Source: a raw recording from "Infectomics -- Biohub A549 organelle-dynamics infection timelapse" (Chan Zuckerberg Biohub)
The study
Live A549 human lung adenocarcinoma cells carrying a fluorescent organelle reporter were imaged in 3D over time on Mantis, a label-free and light-sheet fluorescence microscope. With this marker the archive has uninfected controls (12 fields), dengue virus at MOI 5 (12 fields) and Zika virus at MOI 5 (6 fields, all from well C2).

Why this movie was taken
It is one field of the Zika well, part of a systematic collection for comparing organelle dynamics between conditions; it was not chosen for what it shows. Top panel: SEC61B (green, endoplasmic reticulum), a projection that may not span the cells' whole depth, shown at gamma 0.7 with fixed contrast; the brightest parts can saturate. Bottom panel: label-free phase of the same field, one plane. A viral sensor (magenta) is listed, but this well shows only background there, so no channel reports which cells are infected. 0.170 µm per pixel; 50 frames, 30 min apart, from 4 h to 28.5 h after infection (taking the archive's 'hours post perturbation' as the first frame). No correction for bleaching, drift or focus. Fields of one well may overlap and are not independent replicates.

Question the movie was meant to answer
Do the endoplasmic reticulum and the cells' appearance change over time after Zika virus is added, and if so when and in which cells?

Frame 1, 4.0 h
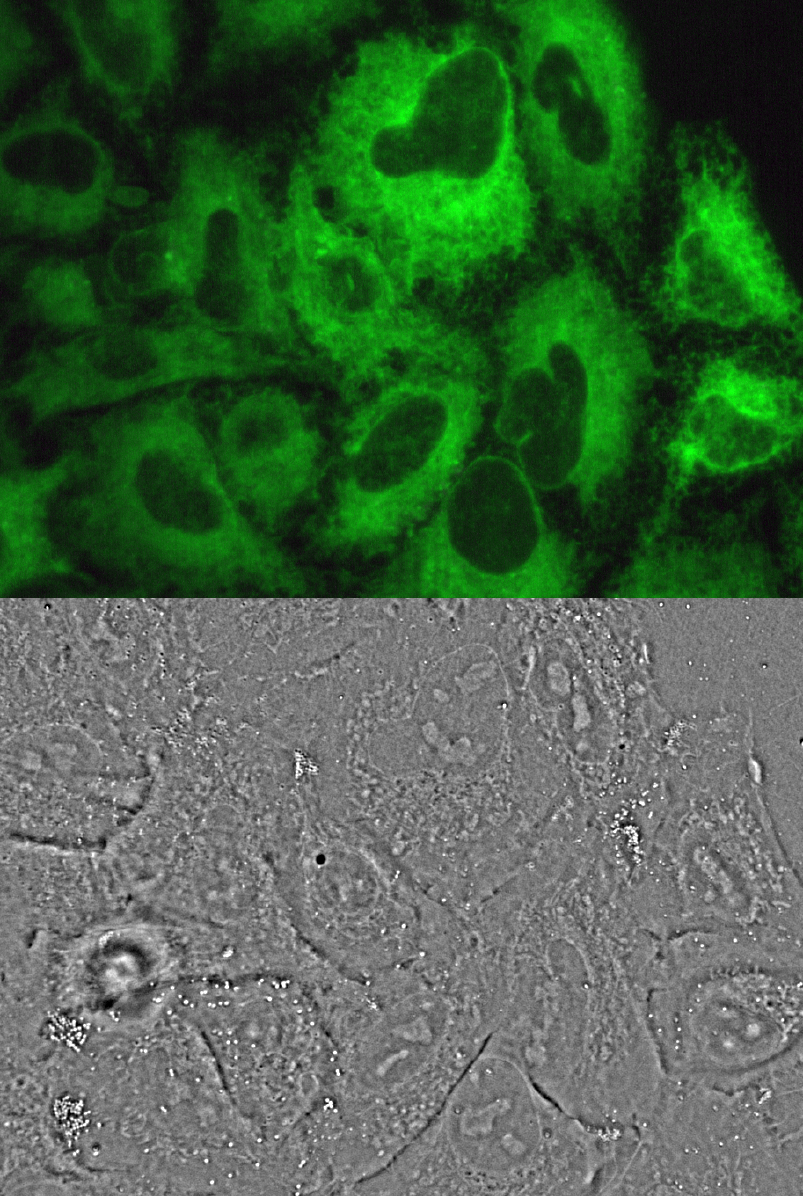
These A549 cells are flat epithelial cells whose endoplasmic reticulum is one continuous membrane system: the nuclear envelope, dense perinuclear sheets and a network of tubules reaching the periphery. SEC61B, a subunit of the translocon through which new proteins enter the ER, marks it all. Here it outlines the nuclei, fills the cytoplasm around them and thins into a lacy mesh at the edges, clearest in the two cells beside the cell-free gap.

Zika virus depends on this organelle. In other work, its RNA is translated into a polyprotein at the ER, and viral proteins then bend the membrane into replication vesicles, often gathered beside the nucleus. The vesicles themselves are too small to see here, but their clustering, or later ER swelling and vacuoles, could be visible.

At 4 h most cells look intact: they are spread, with distinct nucleoli and granular cytoplasm in phase, and their ER shows no obvious large vacuoles. One cell on the left is rounded or raised, for reasons a single frame cannot settle. SEC61B level differs greatly between cells, probably from unequal reporter expression and cell thickness, and several nuclei are lobed or deeply folded. As infection is probably at entry or first translation, I take these as starting variation, not viral effects; no channel identifies infected cells.

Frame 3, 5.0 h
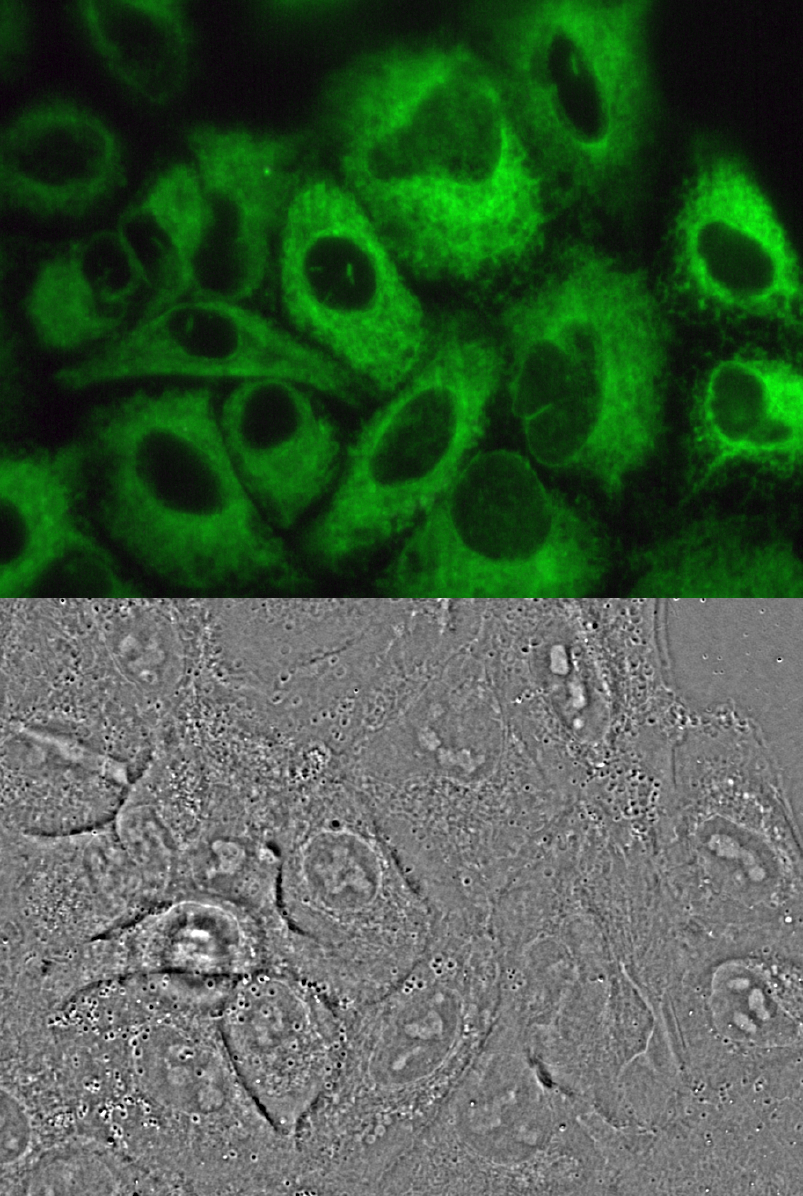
The spindle cell on the left is migrating: its nucleus slides about 13 µm past its neighbours in an hour, and it keeps an unbroken ER-lined nuclear outline. The raised, refractile body seen at 4 h travels with it, directly over that nucleus. It may be the thick middle of the same cell or a second, rounded cell lying on top and out of the ER section; either way, nothing here marks a dying cell. Actin-driven motility in this subconfluent sheet is probably enough to explain the movement.

Most of the apparent ER change is a higher optical section: phase granules reverse contrast together, nuclei of taller cells become sharply outlined, and the broad cell's nucleus blurs as its basal mesh fades. I would not read this as ER loss or condensation.

Folds of nuclear envelope carrying SEC61B persist inside several nuclei, including the cleft in the bilobed nucleus near the centre, so these are stable features. The ER still shows no distinct new perinuclear cluster or large vacuole, so no Zika effect is evident yet.

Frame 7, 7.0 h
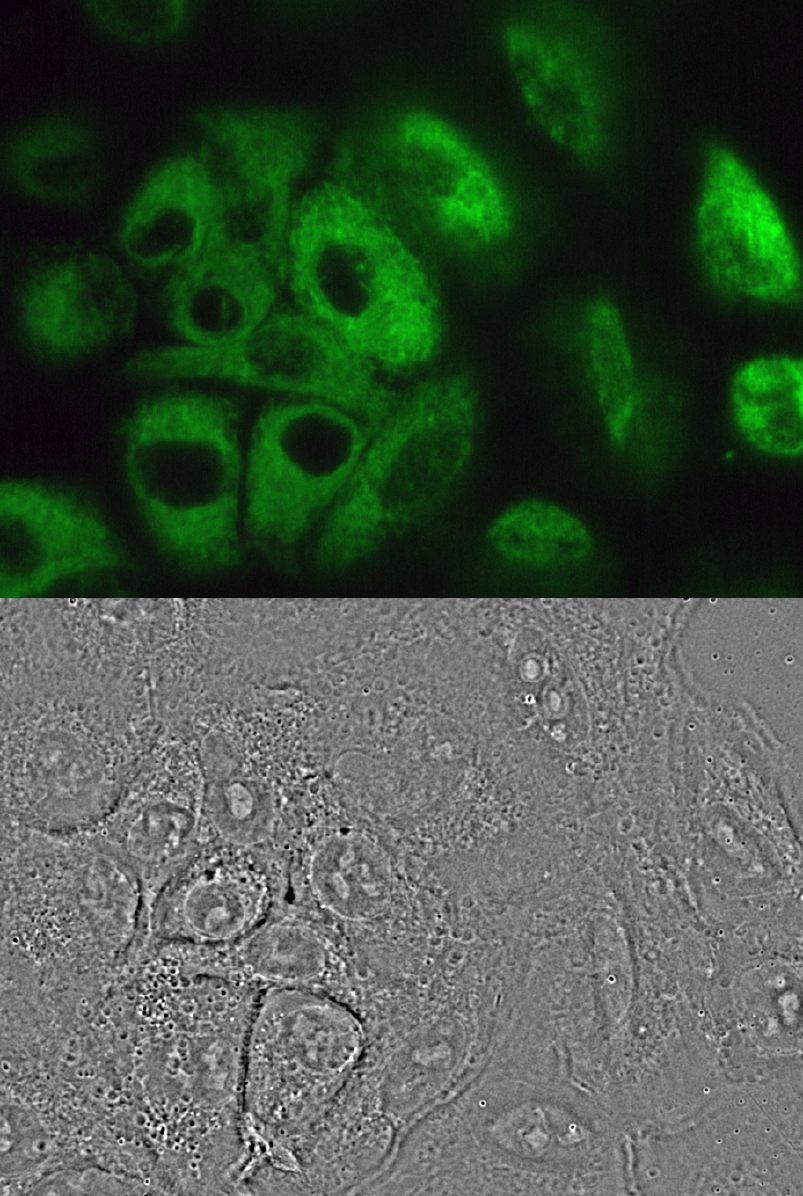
The cells keep rearranging while their ER stays structurally intact; the apparent loss of ER on the right is not collapse. Until 6.5 h those flat cells keep broad SEC61B networks with peripheral tubules. At 7.0 h only caps remain over their nuclei, while phase still shows spread cells with nuclei and nucleoli. The section has probably moved to a higher level that catches only their tallest part, the ER over the nucleus. Taller cells in the left cluster are still cut through cytoplasm and nucleus, so these caps are not viral perinuclear clusters.

In that cluster, the raised body and the spindle cell prove to be two overlapping cells. At 6.5 h a compact oval cell comes into the ER section as a filled disc beside the spindle cell's nucleus, and by 7.0 h it shows its own ER-lined nucleus. The spindle nucleus has meanwhile slid about 12 µm toward the cluster's centre. This fits a rounded cell settling into the sheet while its neighbour crawls out from under it; no division is visible. In the cell near the upper gap, the nucleoli look rounder, possibly just from focus. No Zika effect can be assigned yet.

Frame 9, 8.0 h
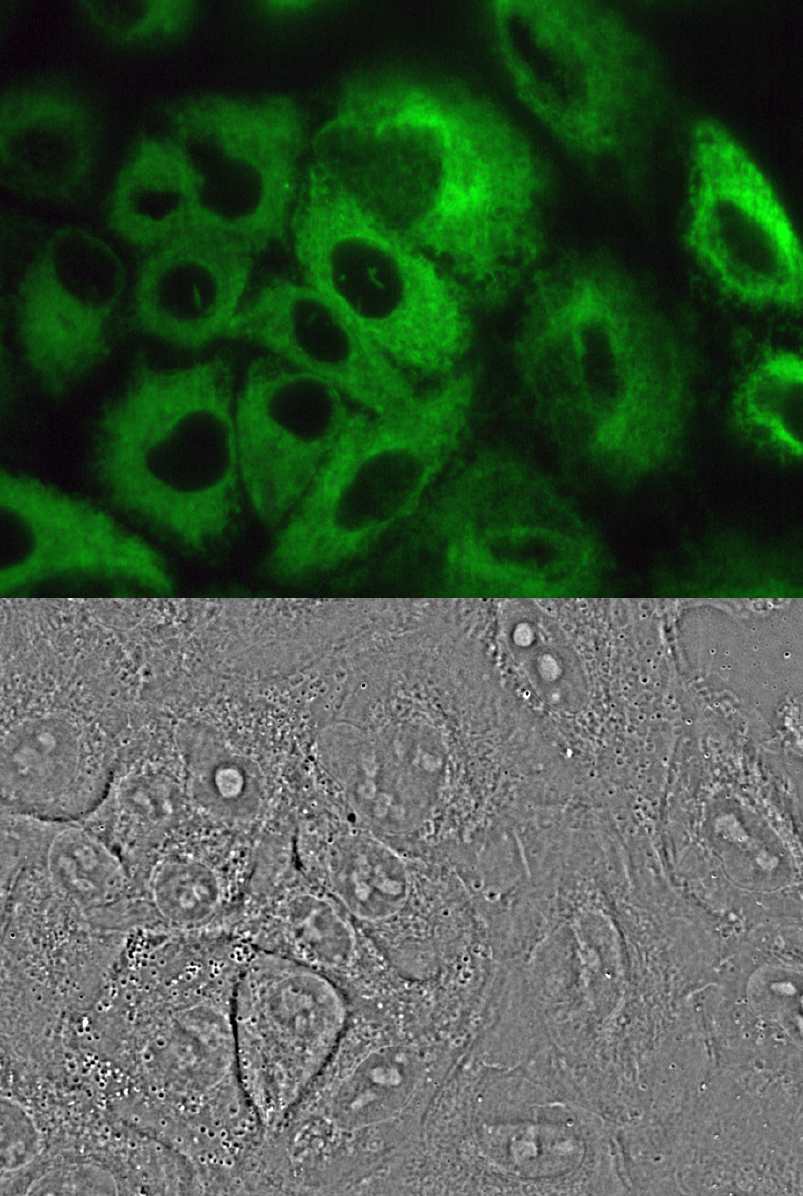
The ER is intact, and its return in the flat cells on the right supports the view that it never collapsed. Over an hour their nuclear caps give way to nuclear outlines surrounded by broad SEC61B networks, as expected if the section moved back down through them.

The spindle cell is still moving: its nucleus advances about 5 µm, and its long rear extension, still present at 7.5 h, is much shorter in the ER signal by 8.0 h. This is probably tail retraction by actomyosin, though part may lie outside the section.

Rod-like SEC61B structures inside the bright central cell's nucleus and its oval neighbour's persist through the hour, fitting stable envelope invaginations. The large upper cell keeps dense ER on one side of its nucleus; this could be thicker cytoplasm, so it is only a place to watch for viral reorganisation. Compact round nucleoli persist near the upper gap while others stay lobed, making focus alone a weaker explanation, but no Zika effect is established.

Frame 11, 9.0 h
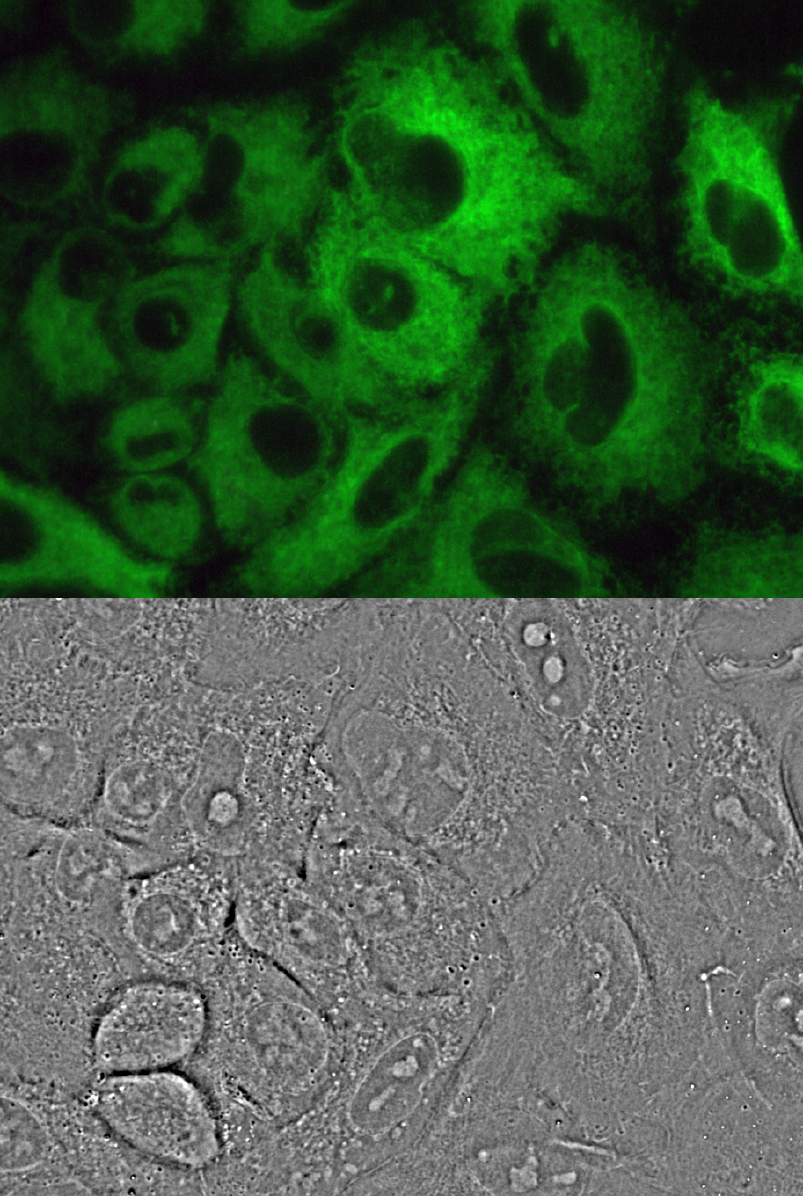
A cell in the lower left of the cluster divides. At 8.0 h it is still in interphase, spread around a smooth, ER-lined nucleus. Half an hour later it has pulled in its edges, its nuclear outline is gone, and SEC61B surrounds irregular ER-free patches, probably condensed chromosomes and spindle in prometaphase or thereabouts. By 9.0 h two rounded daughters lie side by side, each with ER around a small bar-shaped or notched clear zone, as expected for separated chromosomes in telophase. In other cells the nuclear envelope merges into the ER at mitotic entry and re-forms from it afterwards. This rounding and ER remodelling are therefore mitotic, not viral, though division does not show that the cell is uninfected.

In the large upper cell, the dense one-sided ER opens into a broader network as the nuclear outline sharpens, so a shift in section is likelier than a viral cluster. Envelope folds and compact nucleoli persist elsewhere; no Zika effect is evident.

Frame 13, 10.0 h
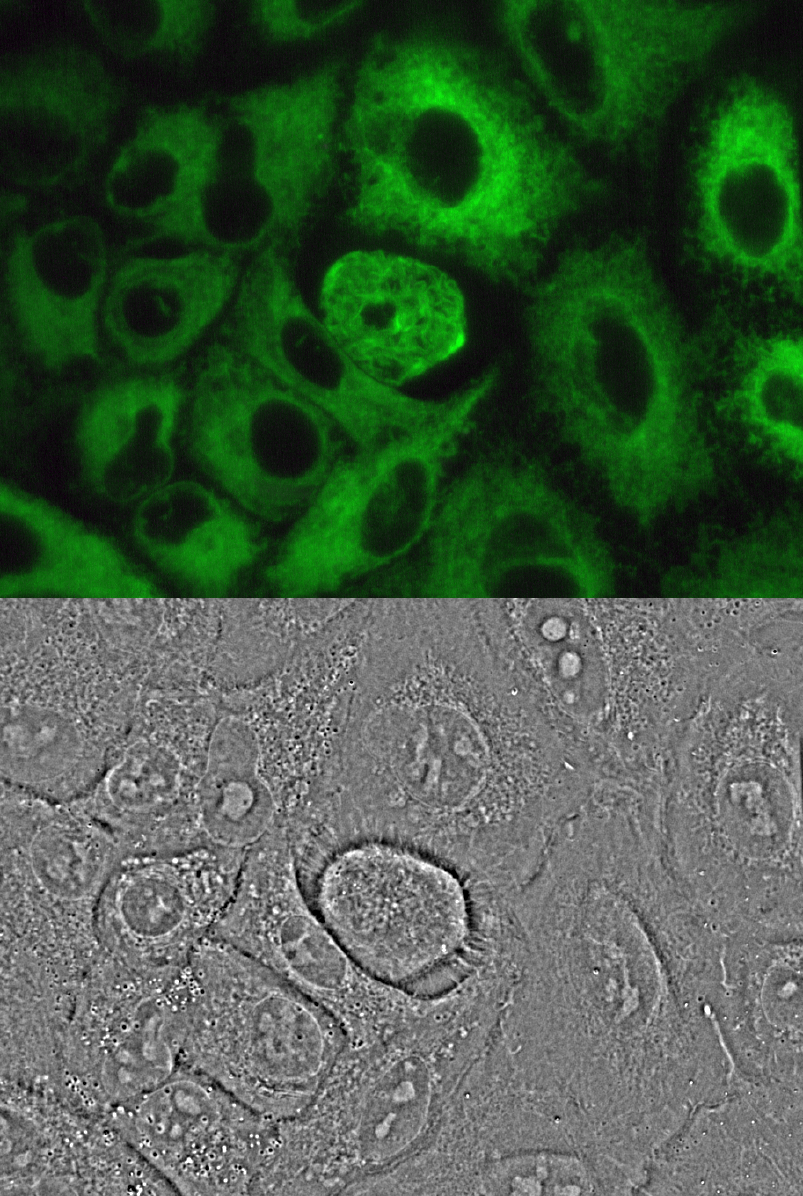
The bright central cell, which carried the rod-like envelope fold, probably enters mitosis. At 9.5 h it is still spread around an intact nucleus with its fold. By 10.0 h it has rounded up and withdrawn its ER from the surrounding area, with retraction fibres in phase still tethering its rim. Its nuclear outline and fold are gone, and SEC61B lies in thick curved strands around a small ER-free patch, consistent with nuclear envelope breakdown and ER reorganised into mitotic cisternae. No chromosomes are resolved, so early death or viral rounding is not excluded, but the tethers and continuous ER make it less likely.

The two daughters have flattened by 9.5 h and rebuilt ER-lined, irregular nuclei; by 10.0 h they show nucleoli, so they have returned to interphase.

In the flat cells on the right, nuclear lobes and clefts fade while the nuclei persist, probably because the section moved. No viral ER cluster is evident.

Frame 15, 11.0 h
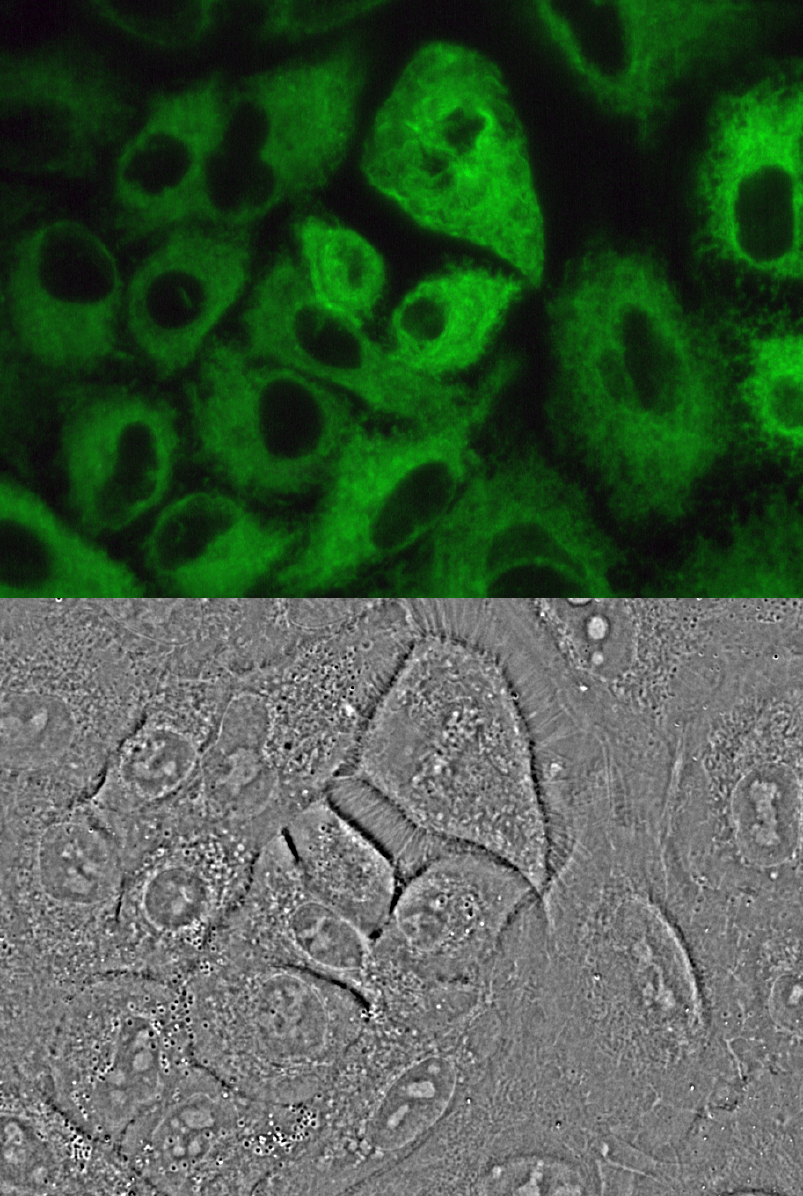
The bright central cell was in mitosis, which settles the doubt at 10.0 h in favour of division over death or viral rounding. By 10.5 h it has cleaved into two rounded daughters, each with SEC61B around a small, irregular clear zone, probably chromosomes in late anaphase or telophase. By 11.0 h both daughters are flattening. The right one has an ER-lined nucleus and a spreading ER network; the left one's nuclear region is smaller and less clear, perhaps cut obliquely.

The large upper cell now probably follows. At 10.5 h it is still spread around an intact nucleus; half an hour later it has contracted into a teardrop tethered by retraction fibres, and its nuclear outline and nucleoli are gone. Curved SEC61B strands surround irregular ER-free patches, fitting nuclear envelope breakdown in prometaphase, though no chromosomes are resolved and its next frames must confirm it. If so, its one-sided ER did not prevent mitotic entry.

Neighbouring cells keep intact nuclei and ER, and the oval cell its envelope fold; no Zika effect is evident.

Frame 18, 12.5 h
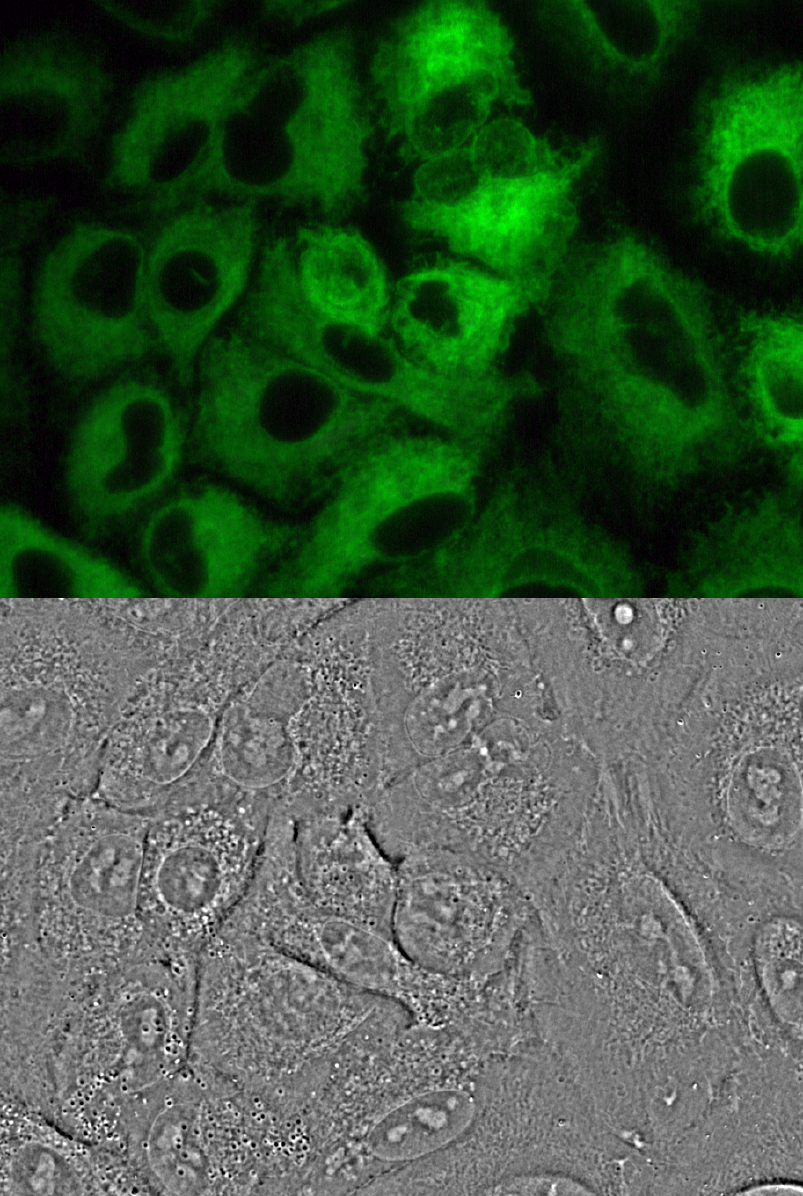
The large upper cell completes mitosis, confirming the prometaphase reading at 11.0 h. At 11.5 h it has shrunk into a smooth oval with ER around a central clear zone, in which phase shows two granular bands, probably chromosomes separating in anaphase. By 12.0 h there are two daughters, already flattening, and by 12.5 h both have nuclear outlines and nucleoli as the envelope re-forms from ER.

The lower daughter's clear zone is already double at 12.0 h and becomes two rounded, SEC61B-lined compartments. It has either two nuclei or one deeply lobed nucleus, perhaps because its chromosomes were enclosed in separate groups; one section cannot tell which. Lobed nuclei were common here from the start, so this need not involve Zika.

Both daughters hold dense ER on the side away from their sister. This mirrored arrangement appears as they leave mitosis, so it is better explained by division than by viral clustering. Elsewhere the ER remains continuous without large vacuoles, and the oval cell keeps its envelope fold; no Zika effect is evident.

